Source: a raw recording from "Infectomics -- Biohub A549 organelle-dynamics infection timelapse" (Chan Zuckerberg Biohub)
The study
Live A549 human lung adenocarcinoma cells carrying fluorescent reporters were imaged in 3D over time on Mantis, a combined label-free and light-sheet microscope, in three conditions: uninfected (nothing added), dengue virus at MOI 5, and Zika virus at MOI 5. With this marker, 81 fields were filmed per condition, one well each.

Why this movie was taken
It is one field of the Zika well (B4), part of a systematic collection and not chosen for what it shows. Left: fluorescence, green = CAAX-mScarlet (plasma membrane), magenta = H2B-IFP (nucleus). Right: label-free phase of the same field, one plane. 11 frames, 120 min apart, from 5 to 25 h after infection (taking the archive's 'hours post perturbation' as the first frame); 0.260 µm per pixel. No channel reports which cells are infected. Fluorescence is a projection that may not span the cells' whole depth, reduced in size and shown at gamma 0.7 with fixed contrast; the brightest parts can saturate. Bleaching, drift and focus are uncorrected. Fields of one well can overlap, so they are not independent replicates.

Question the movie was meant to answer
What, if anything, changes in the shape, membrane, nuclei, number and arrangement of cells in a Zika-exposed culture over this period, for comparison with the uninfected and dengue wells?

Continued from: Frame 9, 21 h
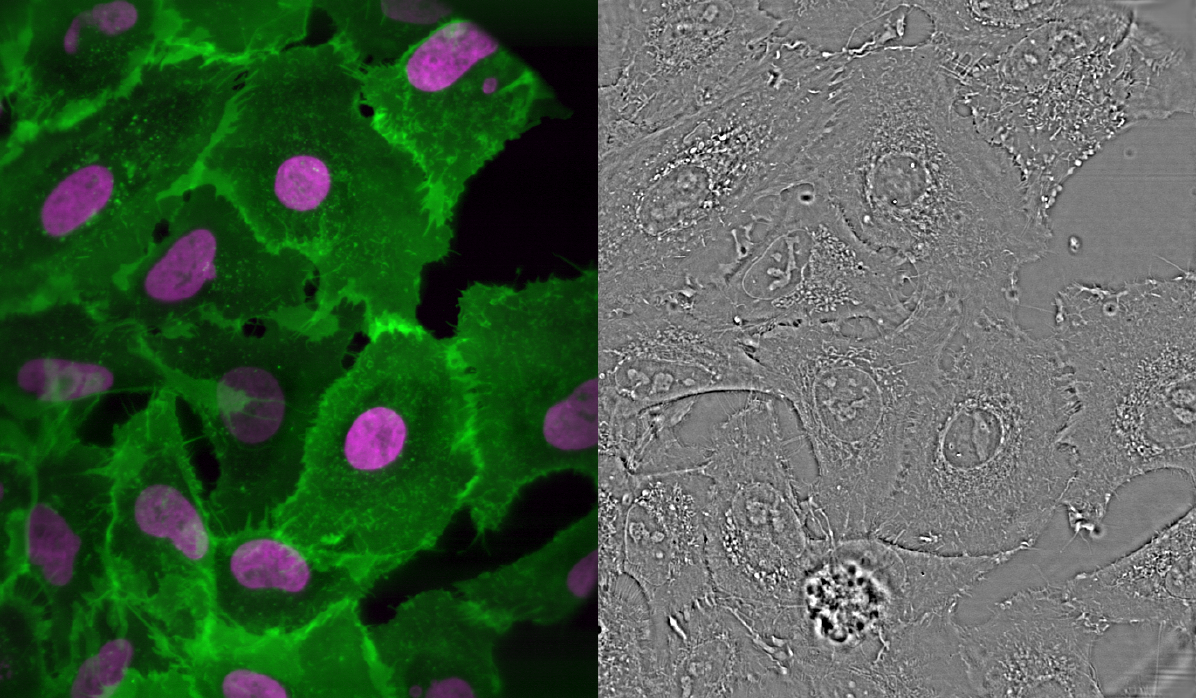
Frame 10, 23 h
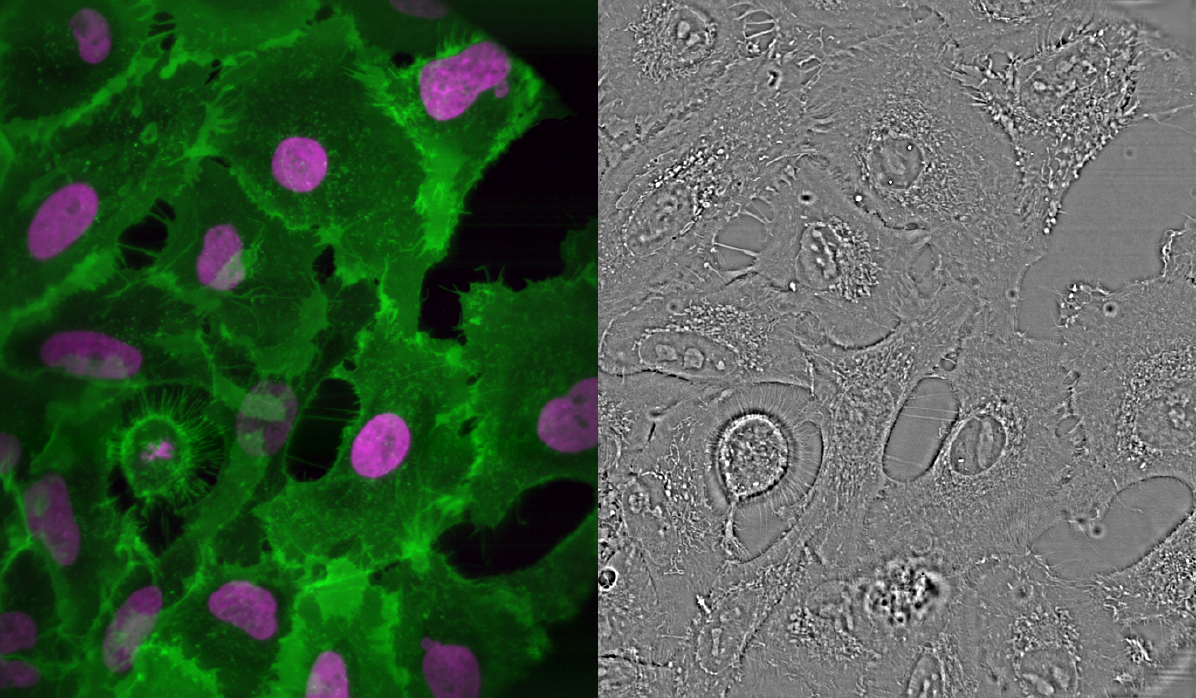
A third cell rounds for mitosis in the crowded sheet, and the dim-nucleus cell appears to be preparing to follow. Just left of the dim-nucleus cell, H2B has condensed into a small, irregular cluster, probably prometaphase, inside a rounded cell. It is probably the cell whose indented interphase nucleus lay slightly lower at 21 h. A dense halo of CAAX-lined retraction fibres spans the ground it vacated, probably preserving its footprint for re-spreading. The smooth outline without blebs favours division over apoptosis, though infection status is unknown.

The dim nucleus, which had enlarged up to 21 h, has lost its nucleoli and sharp rim in phase while its H2B has become coarsely mottled, probably prophase. That cell and its right-hand neighbour have parted, leaving an oval gap crossed by fine strands, with smooth margins suggesting edge tension. A gap also reopens on the upper left.

The bubbly body is more irregular and still lacks H2B, fitting a disintegrating corpse, though focus could contribute. The upper-right cell's H2B body now abuts its nucleus, which has become lobed.

About half of the whole nuclei in view are now indented or lobed, where at 13 to 15 h none were. Zika viroplasms are known to deform nuclei (PMC8699624), but crowding, division and cancer-cell irregularity can too, so this is a lead rather than evidence of infection.

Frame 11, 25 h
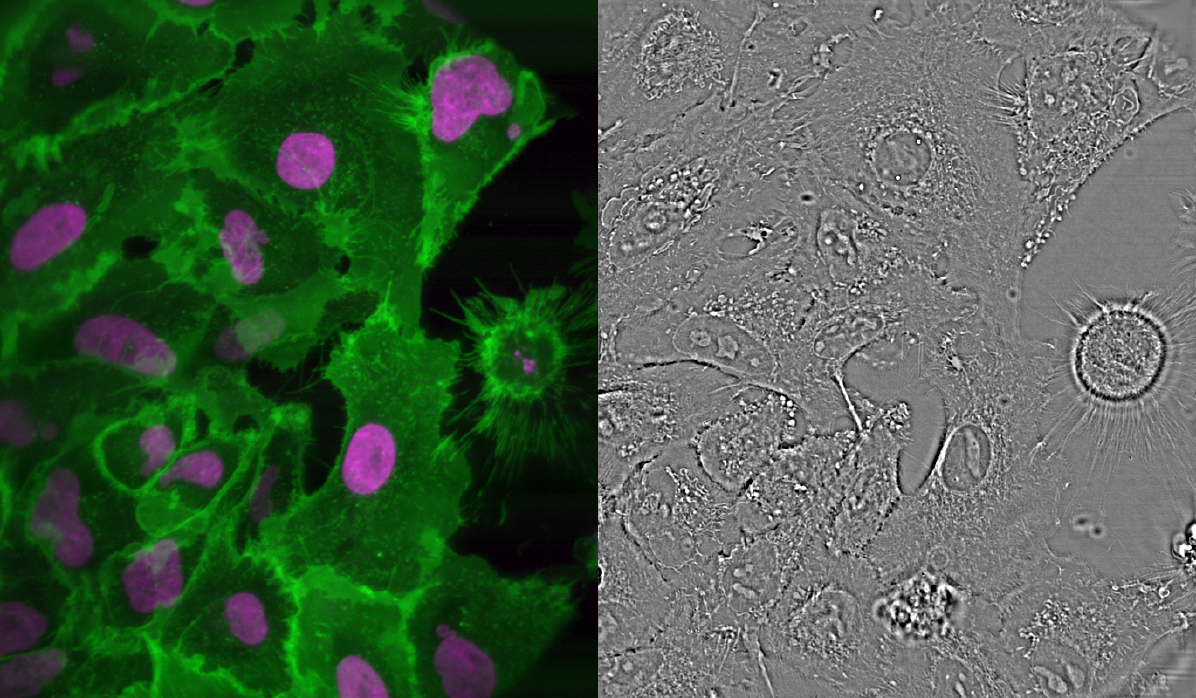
The island gains cells from two probable divisions while another cell rounds up. Where the rounded cell stood at 23 h, two smaller interphase-like nuclei now lie side by side, separated by CAAX-bright borders, so it very probably divided. The dim-nucleus cell very probably did too: its prophase-like nucleus is gone and two smaller, equally faint nuclei flank an enlarged gap. Mitosis itself fell between frames, and the lower nucleus may be only partly inside the projection.

The right-hand neighbour has dismantled its long border and rounded into a smooth sphere, leaving long retraction fibres. Its few compact H2B patches suggest prometaphase or metaphase, probably incompletely captured by the projection; apoptosis is less likely without blebs.

The upper-right nucleus is deeply lobed and its H2B body again stands apart, favouring a micronucleus. A second cell, near the lower margin, also carries a small H2B bud. The upper-left nucleus looks broken in H2B but not clearly so in phase, so partial sampling is plausible. The bubbly body persists.

By 25 h migration and proliferation still dominate, but nearly half the whole nuclei are concave or lobed while others stay smooth ovals. That would suit a mixture of infected and uninfected cells, yet infection is unmeasured and nuclear shape alone cannot show it.

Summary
These A549 cells keep an epithelial island together by balancing lamellar protrusion, cell–cell adhesion and probably actomyosin tension, while division adds cells. From 5 to 13 h, flat interphase cells crawled, pulled out tethers and traded contacts. A smooth, concave free edge formed by 11 h, and by 13 h the separate right-hand cell had joined the island. That contact thinned at 15 h, widened into a long border by 21 h and was gone by 25 h, when its owner rounded up.

Cells with condensed H2B, probably in mitosis, appeared at 15, 19, 23 and 25 h. The first three were followed within 2 h by interphase-like nuclei, so they very probably divided, although anaphase and cytokinesis were never caught. The dim-nucleus cell looked prophase-like at 23 h and had probably divided by 25 h. The arc-edged gap closed by 21 h, but other gaps reopened by 25 h. Nuclei in view rose from about 13 to about 22, through division and cells entering the field. One cell probably died: the largest nucleus vanished between 17 and 19 h, and a bubbly body without H2B took its place as the surrounding contacts opened.

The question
The movie answers partly. This Zika-exposed field becomes more crowded, with contacts exchanged and division continuing. CAAX stays at cell edges, and no widespread vacuolation or cell loss is visible. Rounding comes with condensed H2B and retraction fibres, which favours mitosis over cytopathic damage. What does change is nuclear shape: clearly indented or lobed nuclei made up 4 of 43 whole-nucleus sightings at 5–11 h and 12 of 32 at 21–25 h. The same measure rose from 2 of 46 to 24 of 40 and from 28 of 58 to 31 of 39 in two other Zika fields, against 13 of 61 to 10 of 43 and 11 of 36 to 15 of 34 in two uninfected fields, and 8 of 35 to 10 of 33 in one dengue field. Nuclei are counted repeatedly and baselines differ between fields, so this is suggestive only. Bubbly bodies also appear in both other Zika fields from 19 h, but an uninfected field has one at 5 h, so they are not specific. Without an infection marker, no cell can be called infected; more fields are needed.

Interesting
First, several nuclei became bean-shaped or lobed from 17–19 h while others stayed smooth. In astrocytoma cells, Zika gathers ER into a viroplasm beside the nucleus, mature in most infected cells by 24 h, and the nucleus bends around it (PMC8699624). The timing fits, but crowding and recent division could do the same, so confidence is low to moderate. Staining dsRNA or envelope protein and an ER marker in the same cells would test it.

Second, two cells carry small H2B bodies: one near the lower margin from 17 h, and the upper-right cell, clearly apart from its nucleus at 21 and 25 h. The upper-right cell was never seen to divide, so its body may have been there before or budded off in interphase. Uninfected cells in this experiment carry such bodies too, so a viral cause is unsupported. Lamin and cGAS staining, compared across wells, would help.

Third, the dim-nucleus cell's arc-shaped edge deepened from 11 to 13 h, and the rounded gap lasted until 19 h before neighbours spread over it by 21 h. This suggests a contractile cable resisting protrusion. I am fairly confident about tension but not about myosin; laser cutting and a myosin reporter would test it.

Fourth, the upper-left cell's perinuclear CAAX puncta faded relative to their surroundings from 19 h, while those of a neighbour did not, so bleaching alone is unlikely. Endosomal trafficking or local focus could explain it; Rab or LAMP1 markers in 3D would tell.

